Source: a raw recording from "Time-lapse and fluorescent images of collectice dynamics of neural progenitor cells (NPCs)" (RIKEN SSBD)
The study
The authors culture dissociated neural progenitor cells from E14 ICR mouse embryos and film how these elongated cells align and move in dense culture, around topological defects in their alignment, and in a thin lane. These are cultures, not neuroepithelium.

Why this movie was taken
It is the collection's confined case, with cells in a thin straight lane. Grey is fluorescence from labelled nuclei, probably the study's stable H2B-mCherry marker (inferred from appearance); cell bodies and outlines are not visible. One continuous strip, about 2.67 mm long and 98 µm wide, is cut into four consecutive 667 µm pieces stacked as rows; the right end of each row continues at the left end of the row below, and all rows show the same moment. Widefield, 0.65 µm per pixel; 289 frames, 5 min apart, 0 to 24 h after the first frame (archive values; no printed clock). Contrast is fixed. Time since plating, exact lane width and how the boundaries were made are unknown. No drug or stimulus is recorded. Overlapping nuclei may be hard to separate, and smears along the lane's edges may be optical artefacts.

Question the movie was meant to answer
How do the nuclei of neural progenitor cells move and distribute along and across a thin lane over a day?

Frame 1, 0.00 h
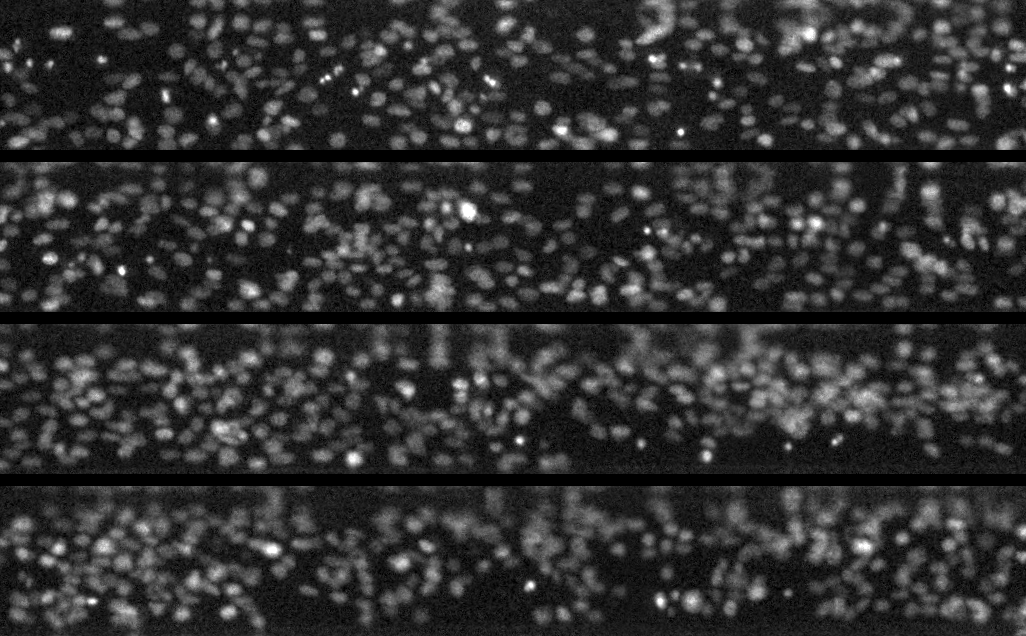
Neural progenitor cells from E14 mouse brain fill this lane, and only their nuclei, probably carrying H2B-mCherry, can be seen. In culture such cells stretch into thin bipolar spindles, with actomyosin and microtubules driving movement along the long axis, often with reversals. In dense culture, elongated cells tend to line up with their neighbours, much like rods in a nematic liquid crystal. A straight wall should add a preferred direction, so the lane tests whether confinement channels the cells along its length, whether opposing streams sort out, and whether cells collect at the walls or the centre. The progenitors can also divide, so crowding may change without migration.

At the start the population is already dense but unevenly spread. Nuclei in the first half of the strip are mostly separate, many of them ovals lying roughly along the lane, which hints that the unseen cell bodies are partly aligned. Farther along, nuclei overlap in crowded clusters, and in one stretch of the third piece they mass toward one wall and leave the opposite side nearly bare. The small, very bright spots are probably condensed chromatin of dying cells or their debris; some larger bright nuclei could be mitotic. A single frame cannot show direction or speed of movement.

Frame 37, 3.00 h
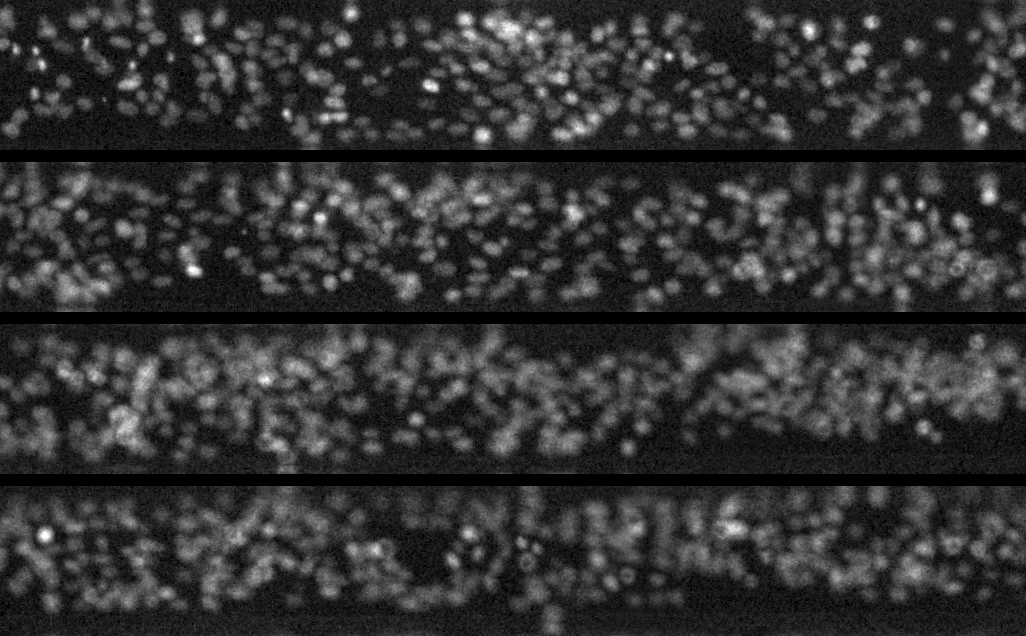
The progenitors stream along the lane in opposite directions, one stream at each wall. Nuclei beside the wall that the third-piece mass lies against travel mainly toward the strip's beginning, and those beside the opposite wall toward its end, both at roughly 1.2–1.5 µm/min. Nuclei in mid-lane go both ways past one another, and some reverse. Isolated nuclei tend to lie along the lane, most clearly near the walls. In other cultures of these cells on ridged substrates, aligned progenitors also move both ways and reverse every one to two hours [PMC11923915]. Here the walls probably guide the elongated cells while collisions sort them by direction. As displayed, both streams keep their wall on the right, so an intrinsic handedness is another possibility.

Crowded groups and gaps meanwhile form and dissolve within an hour or so. In the first piece, fairly scattered nuclei have drawn into a dense band by 2.5 to 3 h, with thinner stretches on either side. The mass along one wall of the third piece persists, but by 2.5 h nuclei occupy part of the ground opposite. Neighbouring stretches empty as others fill, so migration explains this better than division. Softer, ring-like nuclei at 1 and 3 h reflect focus.

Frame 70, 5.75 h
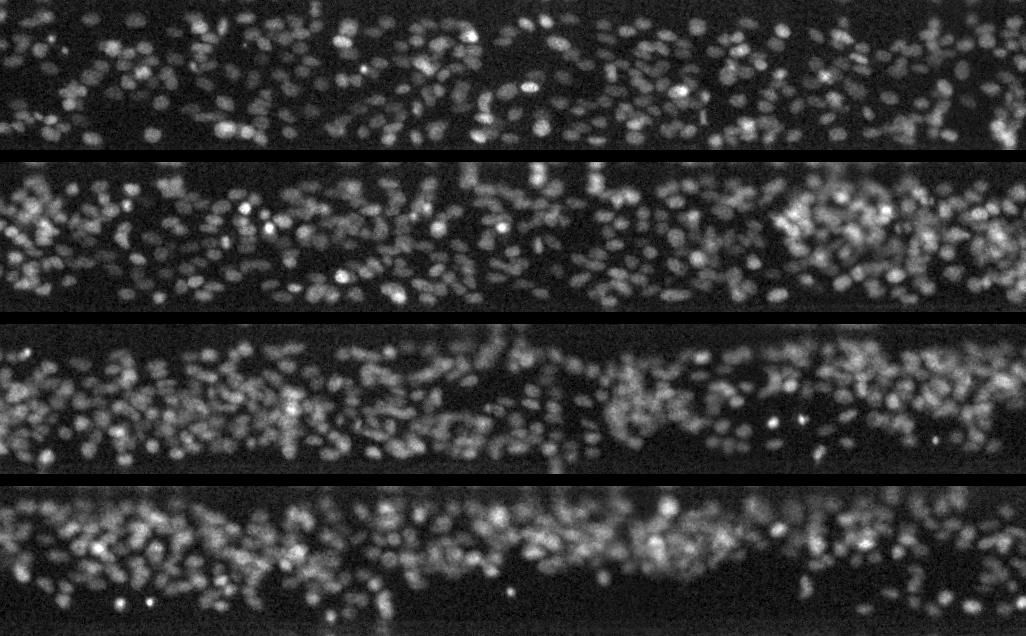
The progenitors are now separating into two states: an open, spread population in the first half of the strip and compact masses with vacant ground beside them in the second. Opposing wall streams continue at about 1.4–1.6 µm/min, but in the second piece cells along both walls now head mainly toward the strip's end. At the mass's wall they leave first-piece neighbours that move the other way, so streams can diverge as well as pass. The dense band in the first piece thins out within about an hour. In the fourth piece, cells draw together against one wall from about 4.8 h, and by 5.75 h a stretch of roughly 250 µm along the opposite wall is nearly empty. The older gap in the third piece narrows and reshapes but never fully closes.

The continuous, rounded edges of these masses suggest cohesion, probably cell–cell adhesion and contractility outcompeting grip on the substrate; uneven substrate is an alternative. Nuclei inside them overlap and blur while many neighbours stay sharp, so cells may be piling up in layers. Extra bright specks around 3.9 h coincide with sharper focus, so they are not evidence of a burst of death.

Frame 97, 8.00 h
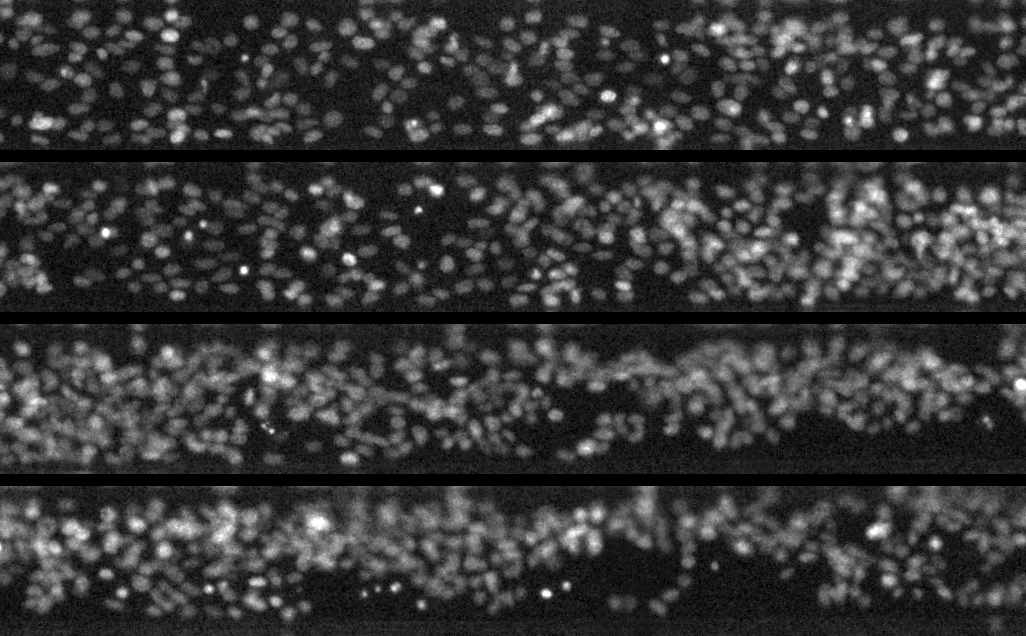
The progenitors' cohesive masses first tighten, then partly re-spread, without settling into fixed aggregates. By about 6.5 h, cells in the second half of the third piece form a nearly continuous band along one wall, with a few hundred micrometres of vacant ground opposite. In the fourth piece, the bare patch lengthens until about 6.8 h, then shrinks and breaks up. By 8 h cells have re-entered parts of it, and a curved row of nuclei crosses another part, probably a string of cells touching or following one another.

Cells reusing vacated ground weakens the idea that a non-adhesive substrate alone excludes them; cell–cell tension competing with traction fits better, though untested. Both masses favour the same wall, so a shared cue or a tilted lane remains possible.

In the second piece, the compact cluster loosens into a broader crowd while the first half thins. Cells along both walls here stream toward the strip's end, whereas many at the mass's wall in the third piece move toward its start. Streams parting before the second piece and meeting near its end would produce just this thinning and crowding. Focus softens around 6.5–6.8 and 7.5 h, so sharper nuclei at 8 h do not prove that the layers flattened.

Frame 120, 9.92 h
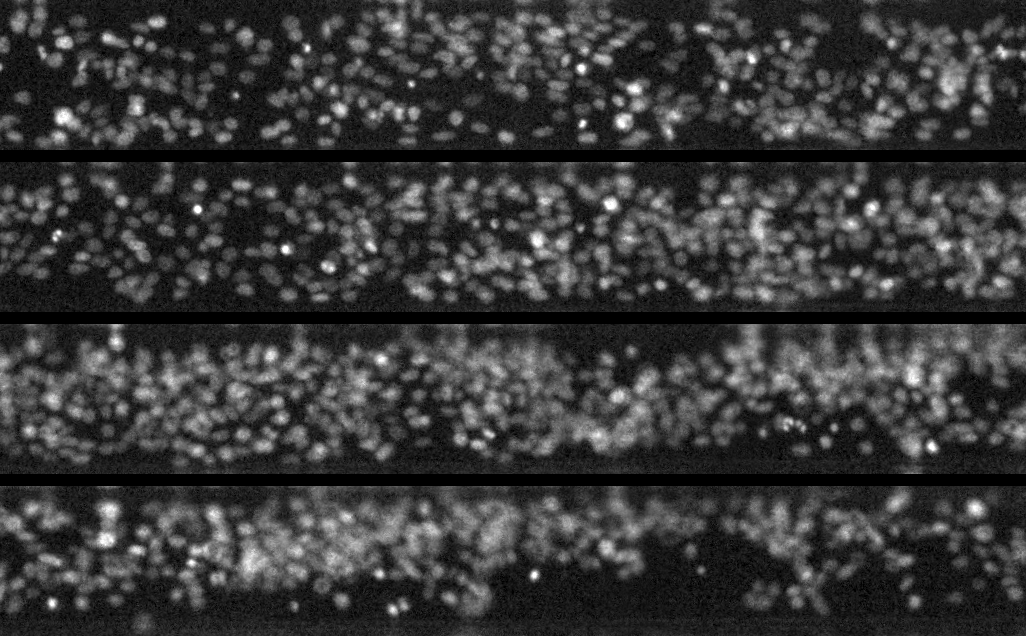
The progenitors redistribute across the lane as well as along it, but only part of the mass changes walls. In the third piece, cells re-enter ground that was bare at 8 h. By about 9.6 h a group midway along lies against the formerly vacant wall, with a new gap at the opposite one. Farther along, from roughly two-thirds of that piece onward, cells stay gathered against the original wall, so a shared cue or tilt could still bias them there while local crowding overrides it upstream.

The fourth-piece mass compacts again and leaves a longer stretch of vacant ground beside it. The curved row of nuclei is gone, so that contact was short-lived. In the second piece, by contrast, the crowd spreads into a more even layer.

The wall streams are changing too. The one toward the strip's end, along the wall opposite the mass, has largely lost its single direction, while movement along the mass's wall persists, in different directions in different pieces. One very bright body in the third piece, probably a dying cell, moves about 65 µm toward the strip's start between 8 and 9.6 h, perhaps carried by neighbours. Focus softens around 8.7 h, so blur then is not evidence of layering.

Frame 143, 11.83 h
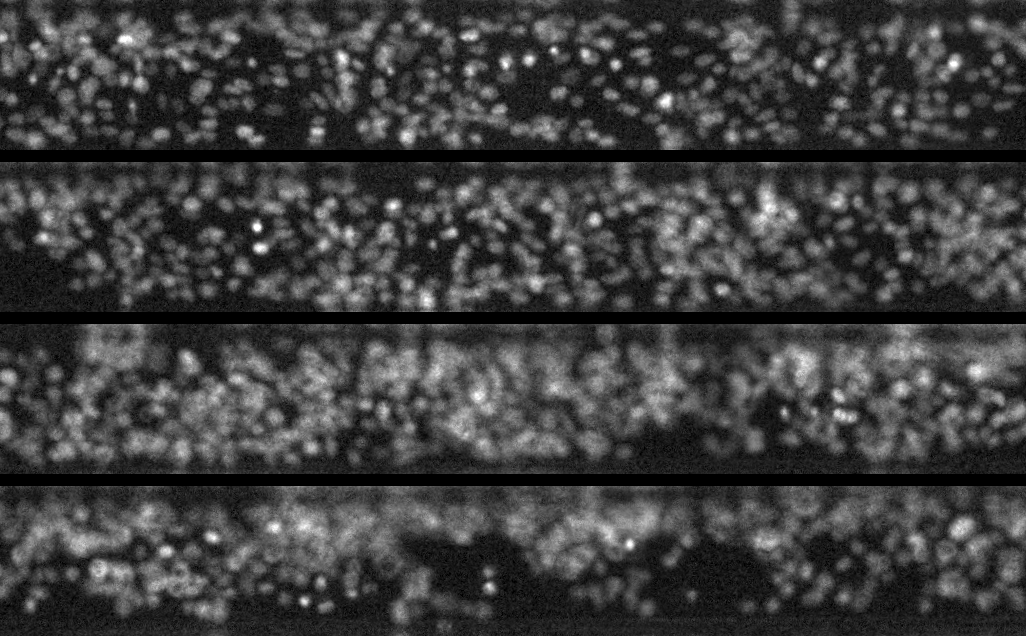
The progenitors are now breaking up the large vacancies by re-spreading from their cohesive masses. In the fourth piece, cells first stretch the mass into a thinner, longer band along one wall, leaving the opposite side almost empty by about 10.6 h. From 11.2 h, lobes of cells extend across the lane, and by 11.8 h they have divided the bare ground into smaller pockets. A cohesive band sending out groups would do this, with traction locally overcoming cell–cell tension, though cells arriving along the lane could contribute.

In the third piece, cells close the midway gap by about 10.6 h and span the lane, while a new notch opens at the opposite wall by 11.5 h. Bright fragments nearby, probably from dead cells, shift only tens of micrometres while living cells open and refill the space around them, so not everything is swept along the lane. A small persistent vacancy at the second piece's start shows that the open population also makes gaps.

Focus softens near 10.6 and 11.8 h, so blur then does not establish piling.

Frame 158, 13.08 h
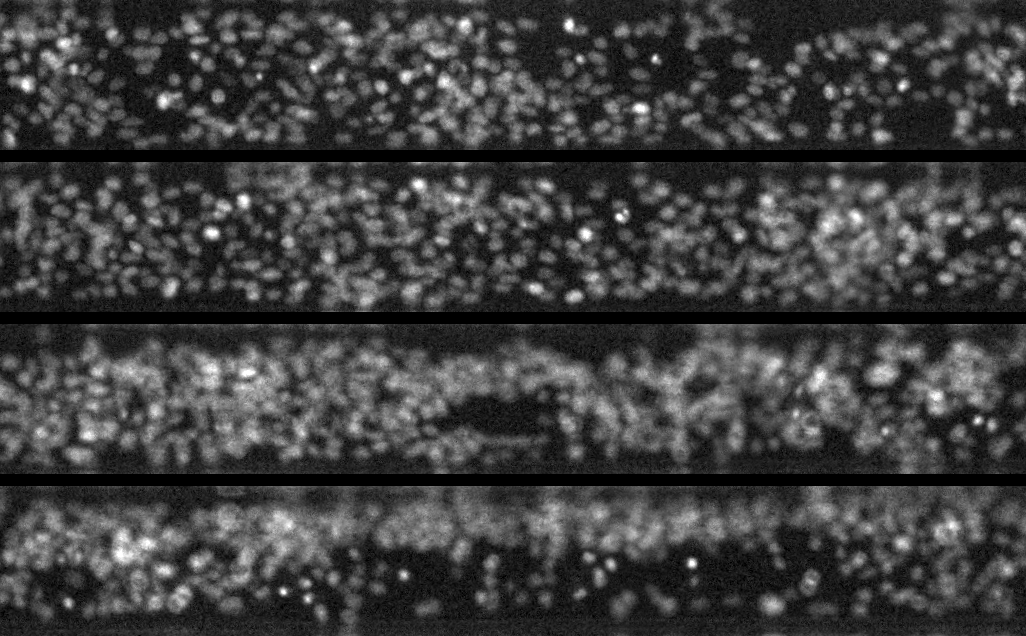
The progenitors' cohesive masses win again in the fourth piece. The lobes that crossed the lane at 11.8 h thin and mostly disappear by about 12.7 h, merging the smaller pockets into roughly 300 µm of sparsely occupied ground. Isolated cells remain near the opposite wall, as if left behind when contacts broke. The earlier re-spreading was thus a temporary swing, probably in the balance between cell–cell tension and traction.

In the third piece, cells fill the wall notch but part farther back, within the mass. A small opening at 12.8 h becomes an enclosed hole about 70 µm long by 13.1 h, with only a thin strand along one wall. Division cannot clear ground this fast; neighbours pulling apart probably can, although cells moving away would look similar.

The vacancy at the second piece's start appears to cross into the first piece, shifting roughly 90 µm toward the strip's start. Cells may be streaming with it, or refilling one side while leaving the other.

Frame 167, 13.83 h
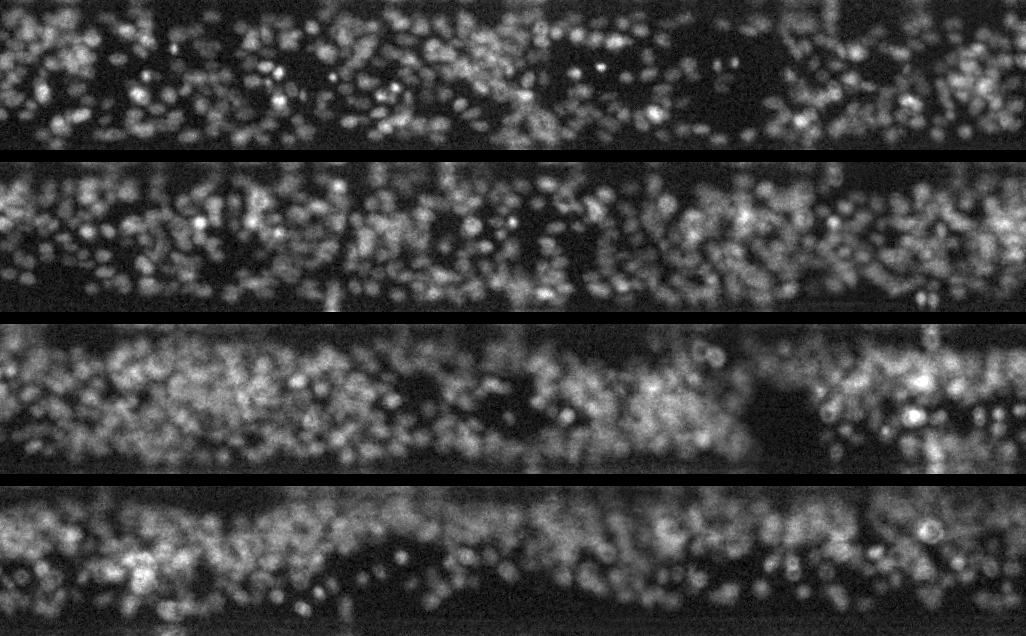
The progenitors' cohesive mass in the third piece now parts at a new site while its older wound partly refills. Cells on both sides of a weak spot separate from about 13.3 h, and by 13.67 h they leave a gap roughly 45 µm wide, joined only by a faint bridge along one wall. The gap then stops widening, and the mass behind it looks compact and rounded. Fast opening followed by arrest suggests contacts giving way under tension and each side retracting, though opposed migration could do the same. Meanwhile, cells re-enter the enclosed hole, leaving two small pockets.

In the fourth piece the swing reverses again. A notch through the wall band is closed by 13.83 h, and the band broadens into the sparsely occupied ground, leaving a shorter vacancy and a thin empty margin.

Near one wall of the second piece, a compact bright body becomes a pair between 13.58 and 13.83 h: possibly a division, but equally a fragmenting dying cell.

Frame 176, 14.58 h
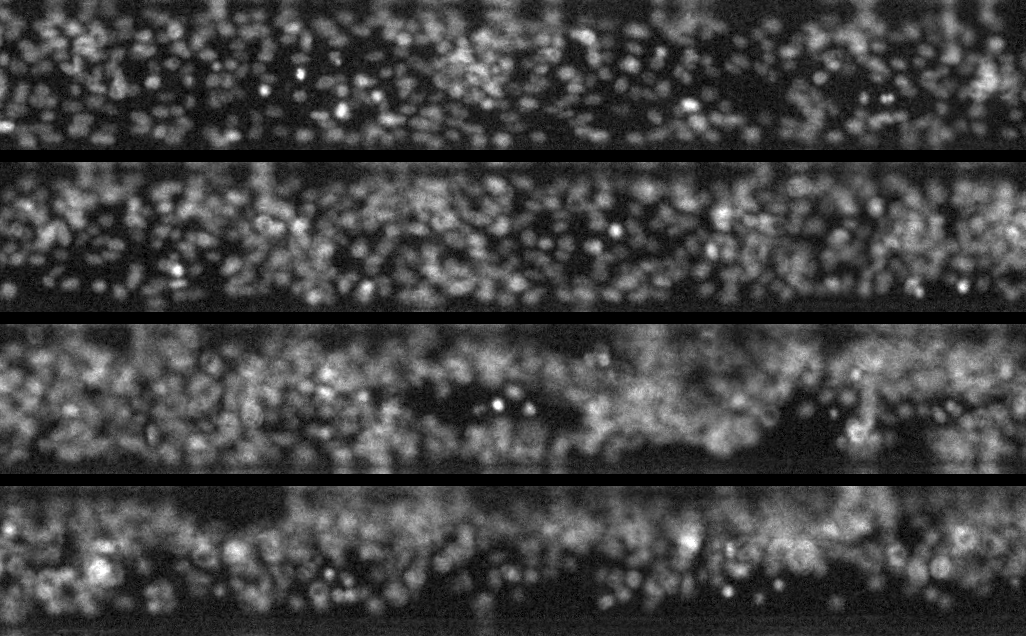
The progenitors' mass in the third piece reopens instead of sealing. Between about 13.9 and 14.1 h the cells separating the two small pockets part, and one enclosed hole then runs roughly 120 µm along the lane and is still open at 14.58 h. Strands of cells persist along both walls, with a few isolated bright bodies, probably dying cells, left inside. Lengthwise opening between intact strands would fit tension or streaming along the lane. Farther on, cells thicken the faint bridge at one wall, so the two masses rejoin there, while the mass pulls off the opposite wall and turns the gap into a wall notch.

In the fourth piece, cells spread farther across the lane, yet from about 14.3 h they retract from the wall they had favoured, leaving a bay about 60 µm long. Spreading may therefore partly be displacement of the band. In contrast, the open population refills its vacancy in the first piece, and small gaps in the second close within 10–20 minutes, consistent with looser, more mobile cells.

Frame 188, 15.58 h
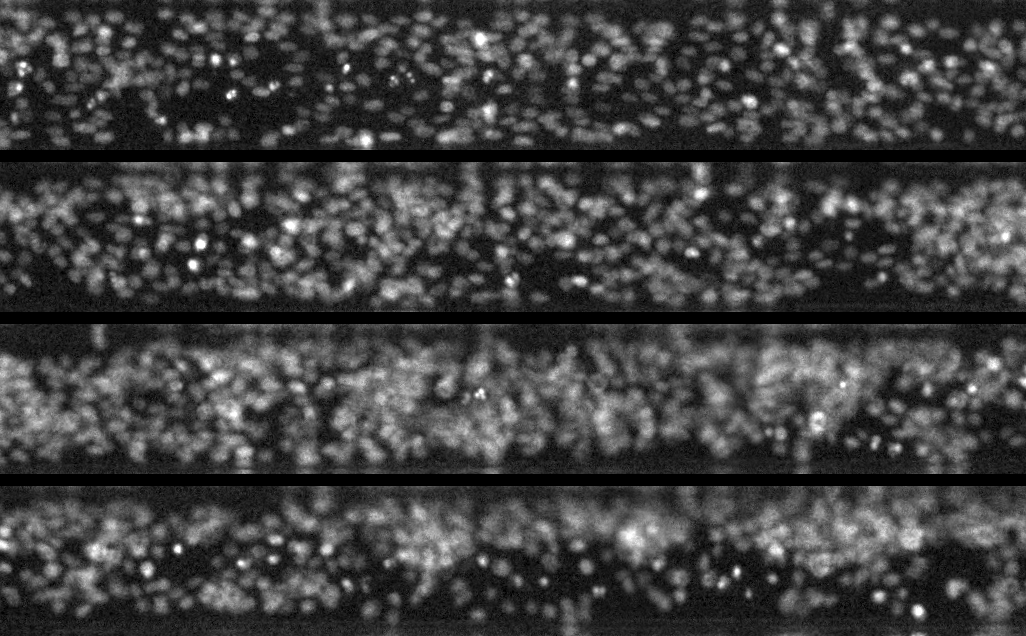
The progenitors' third-piece masses reunite into one sheet spanning the lane. Cells close the enclosed hole over about an hour, starting at 14.58 h, far slower than the final 10-minute parting that joined its pockets. That asymmetry fits sudden loss of contacts followed by crawling repair. The bright, probably dead bodies inside shift only about 10–15 µm as living cells converge around them, arguing against wholesale streaming of the mass. Most of the nearby wall notch fills sooner, by about 15.1 h, leaving sparse ground farther along.

New weak spots appear elsewhere. Near the second piece's end, cells thin out from about 15.25 h and leave a wall gap with few nuclei by 15.58 h, so the more even population can also part. In the fourth piece, cells refill the bay at their favoured wall but gather into separate clumps, leaving isolated neighbours opposite, perhaps as tension pulls the band into aggregates. Softer focus at 15.42 h makes piling there uncertain.

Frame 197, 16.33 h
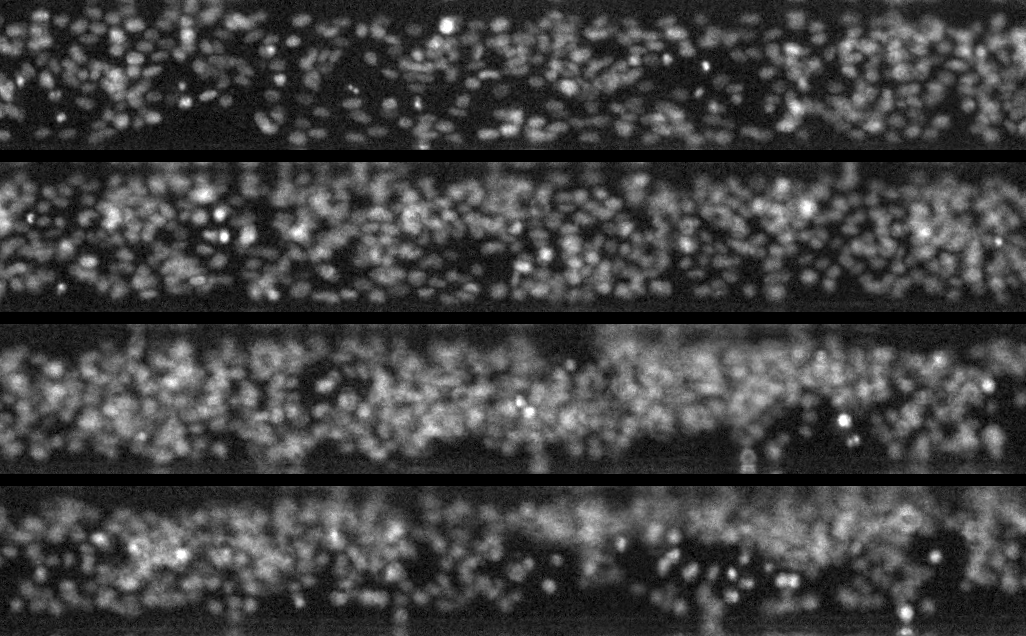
The progenitors' reunited third-piece sheet holds for less than an hour before cells strain apart again. From about 16 h, cells withdraw from one wall in its second half, and by 16.33 h they leave a bare margin well over 100 µm long while crowding the opposite wall. Just ahead, a smaller notch opens at that opposite wall, so neighbouring parts of the mass are shifting to opposite sides. A hole roughly 40 µm wide, holding a few nuclei, also opens within the sheet. This suggests that reunion did not relieve the contractile tension, though migration across the lane could look similar. The bright, probably dead bodies move about 30 µm toward the strip's end, so local drift of the mass is now plausible.

At the second piece's end, cells refill the wall gap by about 16.2 h as the adjacent compact mass loosens, probably supplying them. In the fourth piece, the separate clumps merge back into a wall band, so that aggregation was transient. Softer focus at 15.83 h prevents judging piling then.

